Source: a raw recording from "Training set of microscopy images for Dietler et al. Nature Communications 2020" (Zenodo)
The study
The authors gathered phase-contrast images of live budding yeast (Saccharomyces cerevisiae, W303 background) to train YeaZ, a neural network that segments yeast cells. Per the paper's general methods, cells were held in CellASIC microfluidic chips in synthetic complete medium with glucose, galactose or raffinose, and imaged with a 60x objective and an Orca-Flash4.0 camera.

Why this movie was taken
It is one recording of many, collected so that the training images cover varied cells: normally growing, cell-cycle-arrested mutant and DNA-damaged. Which of these is shown here is not recorded; genotype, sugar, treatment and any stimulus times are unknown, and there is no designated control. One greyscale phase-contrast channel; bright rims around cells are phase halos, not fluorescence. Single panel, 600 x 600 pixels, about 0.108 µm per pixel (inferred, assuming no binning). 75 frames in stored order, inferred to be time order; frame interval, its evenness, and real start and end times are unknown. The field is a crop of a larger image (inferred from the file name). Contrast scaling is fixed throughout, with no registration, so drift or focus changes may remain.
Question for this movie (the record states none): what, if anything, changes in the number, size, shape, budding, internal appearance and arrangement of the cells over the recording, and when?

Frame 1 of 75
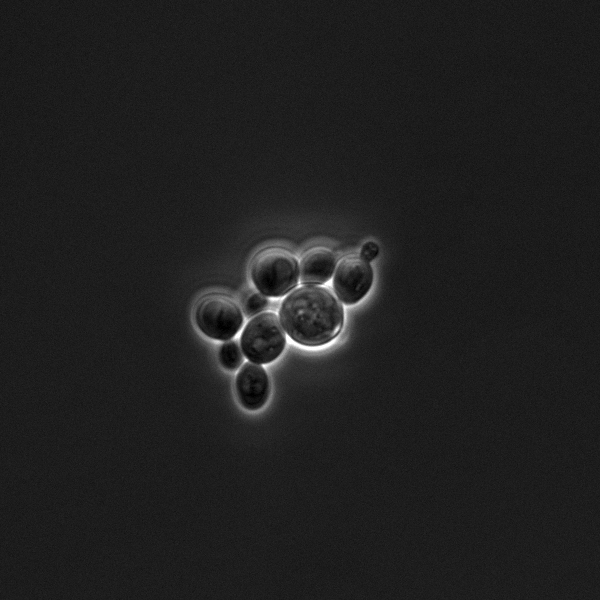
This is a microcolony of budding yeast, probably a few related cells that have stayed together after dividing. A yeast cell grows through G1 and commits to division at Start, when G1 cyclin-Cdk1 activity rises. Cdc42 then polarises actin and secretion to one site, so new wall and membrane go into a bud while the mother's size changes little. After mitosis, septins and an actomyosin ring close the neck, and the daughter, usually smaller, must grow before it buds. The recording can show whether this cycle runs, stalls or fails: arrested cells often keep enlarging without dividing.

At the start the colony has about ten bodies at mixed stages, which argues against a uniform arrest so far. The cell at one end carries a small bud about 2 µm across, so it has probably passed Start recently. Two other small bodies, wedged among larger cells, are probably buds or young daughters; phase contrast cannot show whether their necks are closed. Most large cells are about 5 µm across, but one is about 7 µm, round and paler, with a granular interior. It may be an old mother, or a cell swollen by arrest or stress; one frame cannot separate these. Smooth rounded regions inside some neighbours are probably vacuoles.

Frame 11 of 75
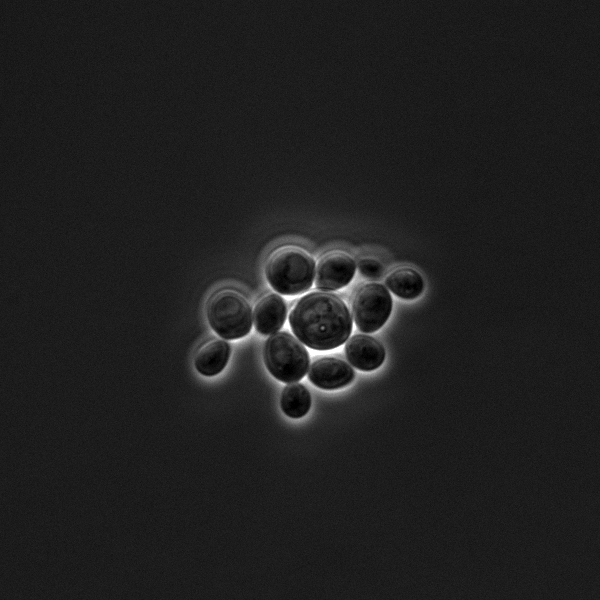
The colony is cycling: growth goes mainly into buds while the mothers stay nearly the same size, as expected for polarised secretion after Start. Three new bodies appear, bringing the count from ten to 13. By frame 2 one protrudes from the large central cell, and it later reaches about 4 µm. This weakens my suggestion that this cell was swollen by arrest; it stays near 6.5 µm and is more likely an old or simply large mother. A tiny bud on the cell below it, clear by frame 3, grows to about 3 µm. It emerged beside the elongated neighbour that had capped that end. That fits axial budding of a haploid after a division, but does not prove it, since a diploid mother may also bud again at either pole [PMC3764181]. The third, beside the upper cells, is out of focus and its parent is unclear.

The original end bud doubles to about 4 µm, then swings sideways around its mother between frames 9 and 11, possibly because cytokinesis has loosened the neck. The two earlier small bodies also enlarged. Granules shift inside the central cell, showing that its contents remain mobile.

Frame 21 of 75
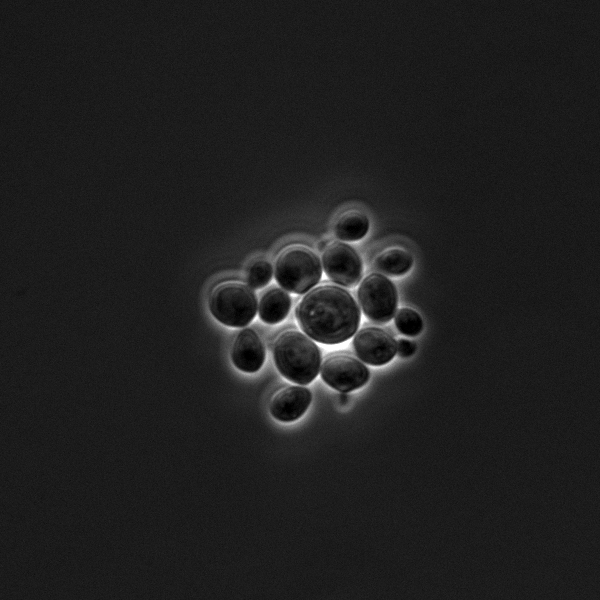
The colony is in a burst of budding, and cells that were small earlier are now budding themselves. New daughters typically wait in G1 to grow, so these have probably reached the size at which Cln3 and dilution of Whi5 permit Start. By frame 16 a bud shows on the displaced wedge cell, and another body beside the central cell, probably its next bud, grows to about 3.5 µm and seems to push the wedge cell outward. The far-left cell and the large right-hand cell have buds by frame 18; the smaller lower-right cell follows by 19 and the elongated bottom cell by 21. This staggered timing argues against arrest or synchrony.

Between frames 16 and 18 the upper cell reorients with the out-of-focus body still at its tip, so it is probably that body's parent. Between 19 and 21 two bodies vanish, probably the wedge cell and its bud. They leave no ghost, so detachment is likelier than lysis. About 17 clear bodies remain.

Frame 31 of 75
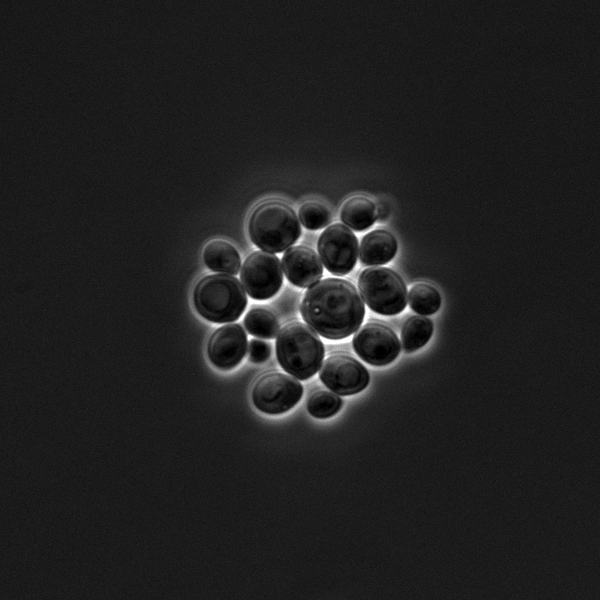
The colony is in another round of budding, rising to about 22 bodies, and a cell first seen during this movie has become a mother. That is the body at the upper cell's tip: a point forms by frame 26 and is a clear bud by 28. It has evidently finished its first G1 and passed Start.

A bud beside the central cell appears by frame 23 and reaches about 4 µm by 31. It is probably another from that mother, whose size again barely changes, and the upper-left cell is pushed outward meanwhile. Another bud enlarges between that cell and the upper cell. Two more emerge between the lower-left cells, by about frames 23 and 26, with uncertain parents.

Between 29 and 31 the buds of the lower-right and bottom cells tilt against their mothers, possibly because their necks have loosened at cytokinesis. Large round vacuoles, probably, now stand out in several cells, notably the far-left one, though a focus shift may contribute. No cell visibly arrests or lyses.

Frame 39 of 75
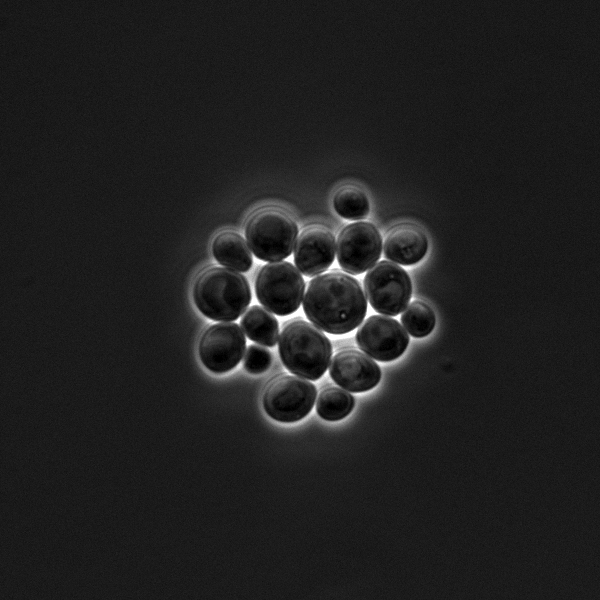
The colony is now mainly separating and enlarging: bodies fall from about 22 to 19 because three leave, while no new bud clearly appears. The daughter-turned-mother at the upper cell's tip disappears with its out-of-focus bud between frames 31 and 32. The lower-right cell's bud swings further, then is gone by 35, which supports my suggestion that its neck had loosened. In budding yeast, daughter-specific Ace2 switches on the enzymes that digest the septum. With no ghosts left behind, release into the flow or out of focus is likelier than lysis.

Neighbours relax into the vacated space. The small body behind the upper-left cell shifts to the upper cell's tip by 36, so the upper cell is probably its mother. The central cell's latest daughter and several other young cells enlarge without visible buds, probably in G1, while the central cell stays near 6.5-7 µm. The last clear bud emerged at about frame 27, so the lull already lasts about as long as one earlier budding interval; that is suggestive, but not enough to call an arrest. One small body between the lower-left cells still grows slowly.

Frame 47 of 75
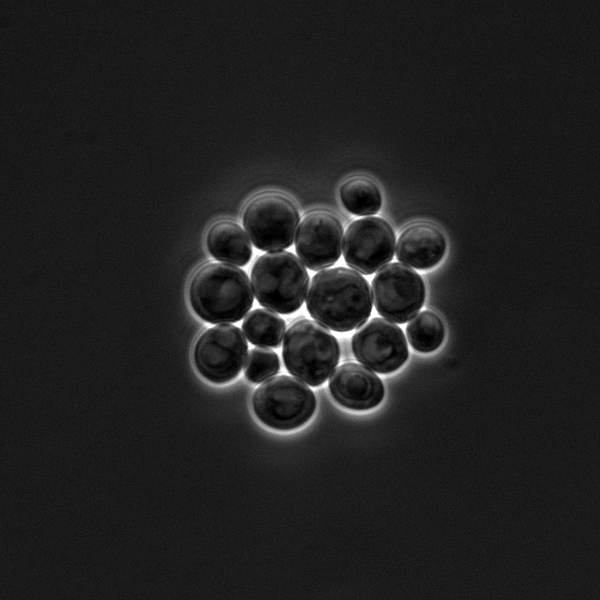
The colony has probably shifted from budding to enlarging without budding, as expected if cells linger in G1 before Start. No clear new bud appears, yet nearly all the large cells except the central one swell by about 0.5-1 µm in diameter: the round bottom cell and the central cell's left neighbour each grow from about 5-5.5 to over 6 µm. Earlier, mothers barely changed while growth went into buds. The last clear bud emerged at about frame 27, so the lull now spans about 20 frames, roughly twice the gaps between earlier buddings, and I would now take arrest seriously. Low G1 cyclin activity is one possible cause, since cells lacking all three Clns fail to start a bud [PMC2291192]; a checkpoint, a nutrient change or buds hidden out of focus are others.

Cell separation still works. The small body born on the elongated cell, which had tilted against the round bottom cell, moves back beneath the elongated one by frame 40 and is gone by 43, leaving 18 bodies and no ghost. The remaining small bodies also grow. The central cell stays near 7 µm and its granules keep moving, so its contents remain mobile.

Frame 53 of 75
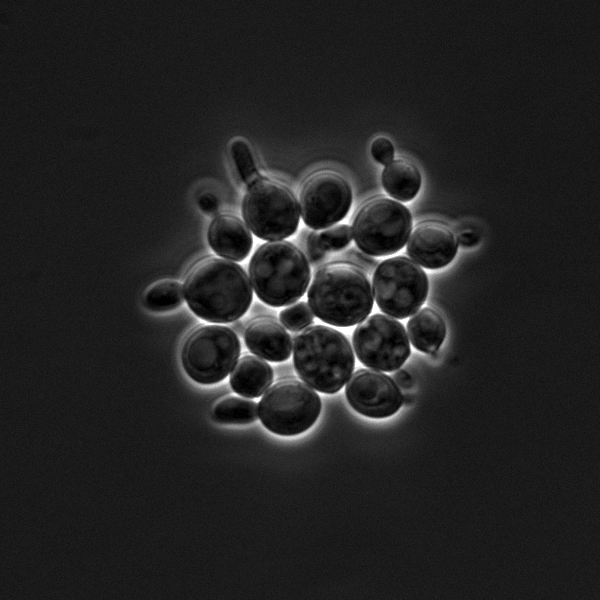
The colony has probably left a shared G1 hold and passed Start almost together, so the lull now looks like a reversible block and hidden buds become an unlikely explanation. A point appears on the small cell at the top edge by frame 48, then several cells bud around 49-50, and at least nine new buds are clear by 53. Cells of about 4 to 7 µm respond together, so reaching a size threshold one by one explains this poorly. Restored nutrients or switched-on G1 cyclin are possible triggers, but none is recorded.

Three buds, on the upper-left, far-left and bottom cells, become 4-5 µm long but only 2-3 µm wide. This suggests prolonged tip growth, which strong G1 cyclin activity or delayed Clb-Cdk1 can cause. Buds inside the colony push neighbours apart.

Several right-hand cells now hold many rounded lobes, probably divided vacuoles, as happens during inheritance or stress. The lower-left cell and the small pair beside it show no clear bud yet.

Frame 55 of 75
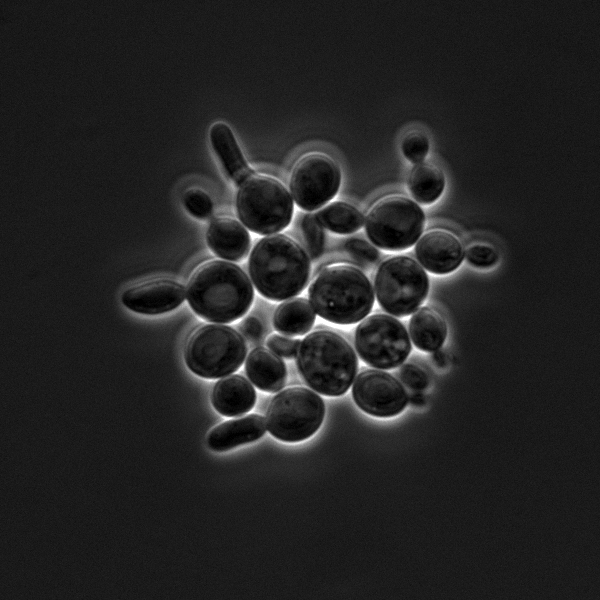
The colony keeps pouring growth into its synchronised buds, and tip growth remains polarised in the elongated ones, as if the Clb-Cdk1 switch to even growth is late. The upper-left, far-left and bottom cells' buds lengthen from about 4-5 to nearly 7 µm in two frames, widening much less, while the far-left mother stays near 7 µm. The top-edge bud stays rounder, so elongation is not uniform. Larger mothers may simply supply more material.

More bodies, probably late buds, surface inside the colony: one beside the lower-left cell and one against the multi-lobed lower cell are faint at 54 and clear by 55, while one above the central cell sharpens and a club-shaped one fills out at the lower pole of the central cell's last daughter, its probable parent. Most other parents are uncertain, but they raise the count to just over 30 bodies. Growing buds push neighbours outward: the lower-left small pair is displaced and the central cell's last daughter shifts away.

In the central cell's left neighbour, several rounded lobes give way to one main pale region; vacuole fusion is possible, but so is a focal change.

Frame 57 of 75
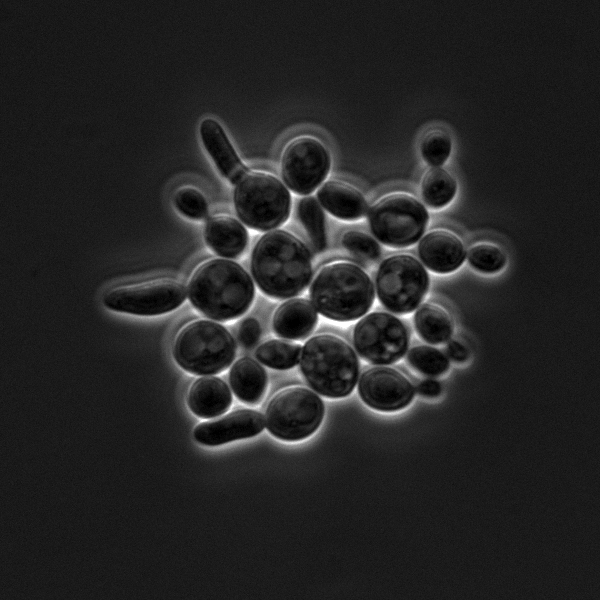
The colony keeps channelling growth into its existing buds, and no division or clearly new bud appears. Cdc42-directed secretion is still focused at some tips: the far-left bud lengthens from about 7 to 9 µm with little widening, while its mother stays near 7 µm. The bottom bud gains just over 1 µm and the upper-left bud about 0.5 µm or less, so the rate differs between cells. Such persistent tip growth still fits a delayed Clb-Cdk1 switch, though the cause is unknown.

The small lower-right buds sharpen and enlarge. The bud beside the multi-lobed lower cell reaches nearly 5 µm and tapers to a neck on that cell, its likely mother. The large upper-right cell's bud also grows, pushing the central cell's last daughter outward.

Vacuoles are remodelling: the single large vacuoles of the far-left and lower-left cells give way to several lobes by frame 56. The central cell's left neighbour now shows three lobes, so its suggested fusion was not lasting. Inheritance into buds could drive this; stress or focal change remains possible.

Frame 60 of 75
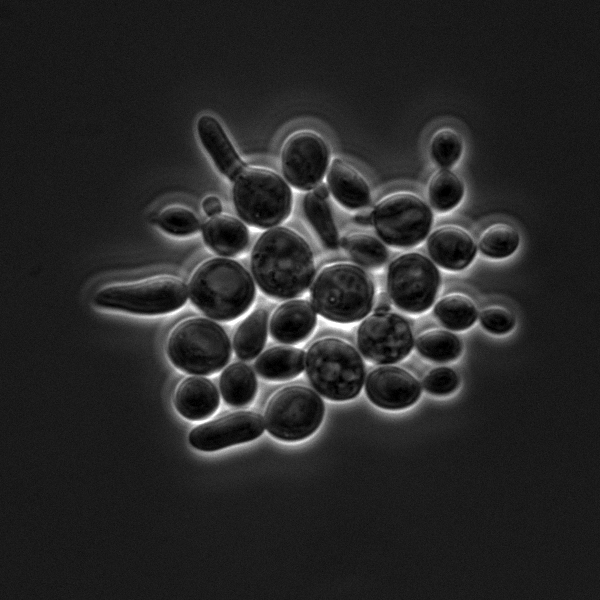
The colony keeps feeding growth into existing buds, and some mothers have begun a second wave of budding. By frame 60 the small left-hand mother and the upper-right large cell each push out a new bud beside the previous one, which remains next to them. Two more small bodies appear. One is on the multi-lobed right-hand cell. The other is between the central cell's last daughter and the club-shaped bud at that cell's lower pole, so it is probably that cell's second bud.

The upper-right cell's older bud also tilts, so one reading is that its neck has loosened and the mother has re-entered Start, budding next to the old site. Alternatively, bud emergence is repeating without division, as in cells with G1 cyclin but little Clb-Cdk1. Phase contrast cannot show nuclei or septa, so both remain open.

The far-left bud reaches about 10 µm, while the upper-left bud has nearly stopped growing. The lower-right buds and the body beside the lower-left cell enlarge sharply. The far-left cell regains one large pale region, suggesting that vacuole lobing is reversible, though focus may contribute.

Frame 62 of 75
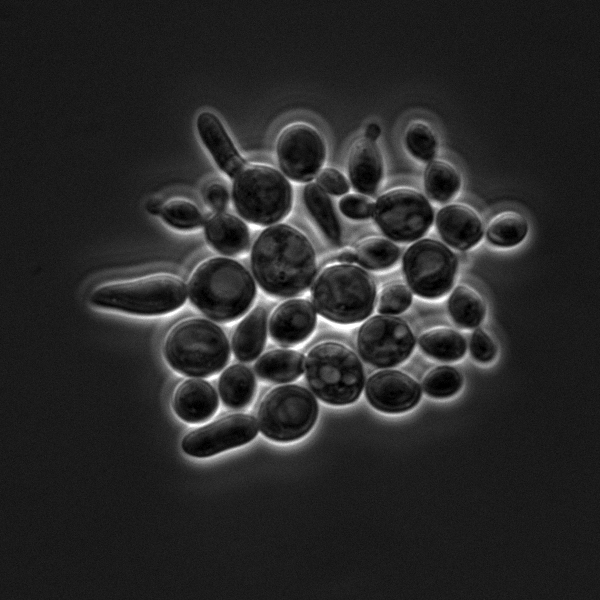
The second budding wave has spread from mothers to the burst's daughters, so some new cells are passing Start almost as soon as they have grown. The upper-right cell's older bud swings upright and by 61 shows a point at its far tip, a clear bud at 62; the left-hand mother's older bud also carries a small tip bud. Both sites lie opposite the mother, which weakens my earlier suggestion of haploid axial budding: distal first buds are typical of diploids. Repeated G1 cyclin-driven emergence without division remains possible, but second buds about ten frames after the burst match earlier intervals, so normal cycling suffices for the mothers.

The second bud of the upper-right cell, and those by the club-shaped body and multi-lobed right-hand cell, widen to about 3.5 µm, pushing neighbours outward. Growth of the elongated buds has nearly stopped. The multi-lobed cell now shows fewer, larger lobes, possibly fusing vacuoles, though focus may contribute.

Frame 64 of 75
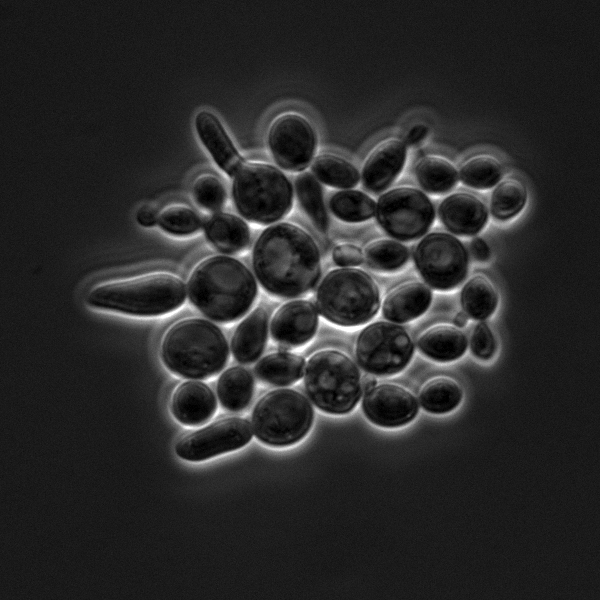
The colony's second budding wave is still spreading, so cells keep passing Start at staggered times while earlier buds draw most of the growth. Small bodies surface beside the right-hand vacuolated cell, between two right-edge cells, beside the multi-lobed lower cell and beneath the bud at the central cell's lower left. They are faint at 63, clearer by 64, and lift the count from about 40 to 44; most of their parents are uncertain. A young interior cell's distal tip bud widens and looks pale, probably lifted from focus, adding another opposite-mother site.

Younger buds grow fast: the one beside the club-shaped body and the one left of the right-edge group go from about 3.5 to 5 µm. The long buds barely change, so their prolonged tip growth has effectively ended.

The upper-right pair topples together between 63 and 64, still joined, suggesting its base neck loosened or neighbours pushed it. The far-left vacuole lobes again while the pale region of the central cell's left neighbour enlarges, though focus may contribute.

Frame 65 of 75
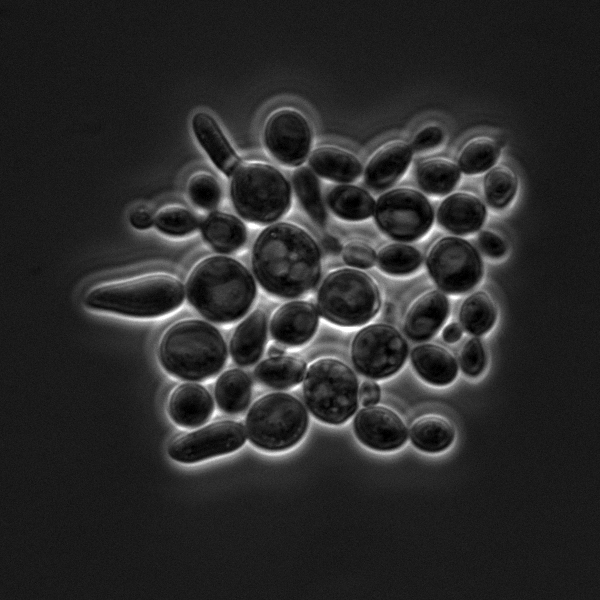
The colony is still channelling growth into second-wave buds, and their expansion is now rearranging the colony. The body beside the multi-lobed lower cell widens to about 3 µm, and the adjoining lower-right pair moves outward by about 3-4 µm, still joined, probably pushed by it. The right-hand vacuolated cell's bud goes from about 2 to 3 µm, the bud between the two right-edge cells becomes a clear 2 µm sphere, and the upper-right and left-hand tip buds also enlarge.

Start is probably still being passed: a new dark body about 2 µm across appears at the club-shaped cell's narrow end, perhaps its first bud, and a faint one surfaces in the gap between the central cell and the multi-lobed right-hand cell. The long buds stay unchanged.

The pale region in the central cell's left neighbour gives way to several lobes while the far-left cell's lobes merge into one. Opposite changes in the same frame favour cell-by-cell vacuole fission and fusion over a uniform focus shift.

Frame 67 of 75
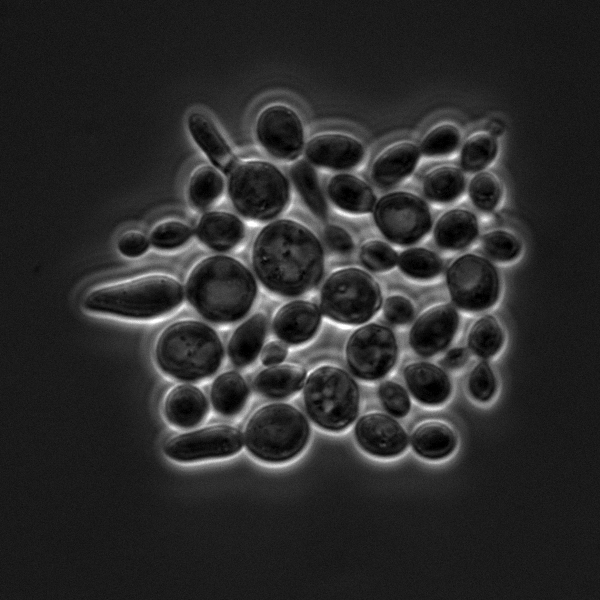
The colony is still adding mass mainly through second-wave buds, and a few more young cells are passing Start, bringing the count to about 48 bodies. A small bud is clear by 67 on the outer tip of the upper-right corner cell, where 65 showed only a point, and a fainter body surfaces below its neighbour. The body in the gap between the central cell and the multi-lobed right-hand cell is now a clear 3 µm bud, and the one at the club-shaped cell's narrow end reaches about 3 µm. The club-shaped cell is therefore probably budding, though the bud's attachment is not certain.

The right-hand vacuolated cell moves outward by about 2 µm as buds fill the interior. The body beside the multi-lobed lower cell draws away from it, so that cell is less likely its parent. The long buds stay nearly unchanged.

Vacuoles still remodel cell by cell: the lower-left cell's pale region becomes lobed, while the lobes in the central cell's left neighbour merge into a broader region. Dark granules there are possibly polyphosphate.

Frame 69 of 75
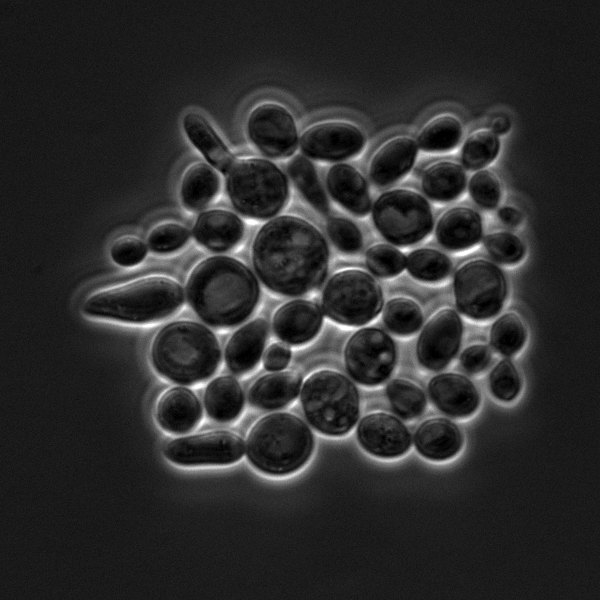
The colony is still in the growth phase of its second budding wave. Secretion fills buds that already exist, and no clearly new bud starts. The bud in the gap beside the central cell and the body beside the multi-lobed lower cell each widen from about 3 to over 4 µm. The bud between the two right-edge cells goes from about 2.5 to over 3 µm. The faint right-edge body from frame 67 is now clear at about 2 µm, while the corner bud gains little.

This expansion pushes the colony's free edge outward: the right-edge pair and the cell below it move 2-3 µm. The long buds stay nearly unchanged. The central cell still measures about 6.5 µm, but its left neighbour, just over 6 µm at frame 47, has slowly reached about 8 µm and is now the largest cell, with no bud I can assign to it. That suggests a cell that keeps making mass without passing Start, or one whose bud is hidden.

Vacuoles again change cell by cell. The lower-left cell's lobes give way to one pale region, consistent with fusion, while the upper-right large cell's round vacuole becomes indented, perhaps starting to divide. The multi-lobed right-hand cell now shows two especially pale lobes, though focus may contribute.

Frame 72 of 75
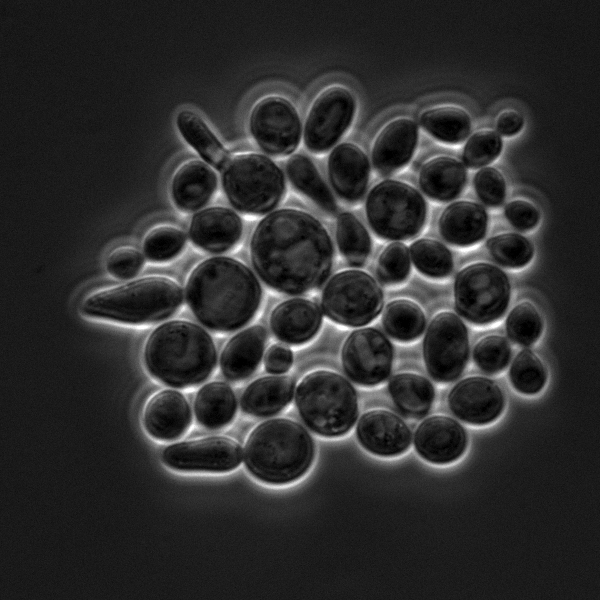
The colony is still filling its second-wave buds, and the count stays near 48 with no clearly new bud. The right-edge bud widens from about 2.5 to 3.5 µm, the corner bud from 2 to nearly 3 µm, and the club-shaped cell's end bud lengthens to about 5 µm; a faint cap at that bud's far end could be a new bud or a focal overlap. Mothers are enlarging too: the central cell's left neighbour reaches about 8.5-9 µm, and the lower-left, bottom and far-left cells each gain about 0.3-0.4 µm, while the central cell stays near 6.5 µm. The upper-left and bottom long buds stay unchanged, but the far-left one widens near its base, so its growth is no longer confined to the tip.

Growth in this packed layer turns neighbours: an oval top-edge cell swings outward, and by 72 an interior pair bends sharply but stays joined. Loosened necks may contribute, but bending alone cannot show cytokinesis.

The upper-right large cell's indented vacuole becomes two lobes by 71 and about three by 72, supporting the suggested division. The right-hand vacuolated cell's single pale region also breaks into lobes, after its bud had grown, so inheritance alone explains this less well; osmotic or nutrient stress remains possible.

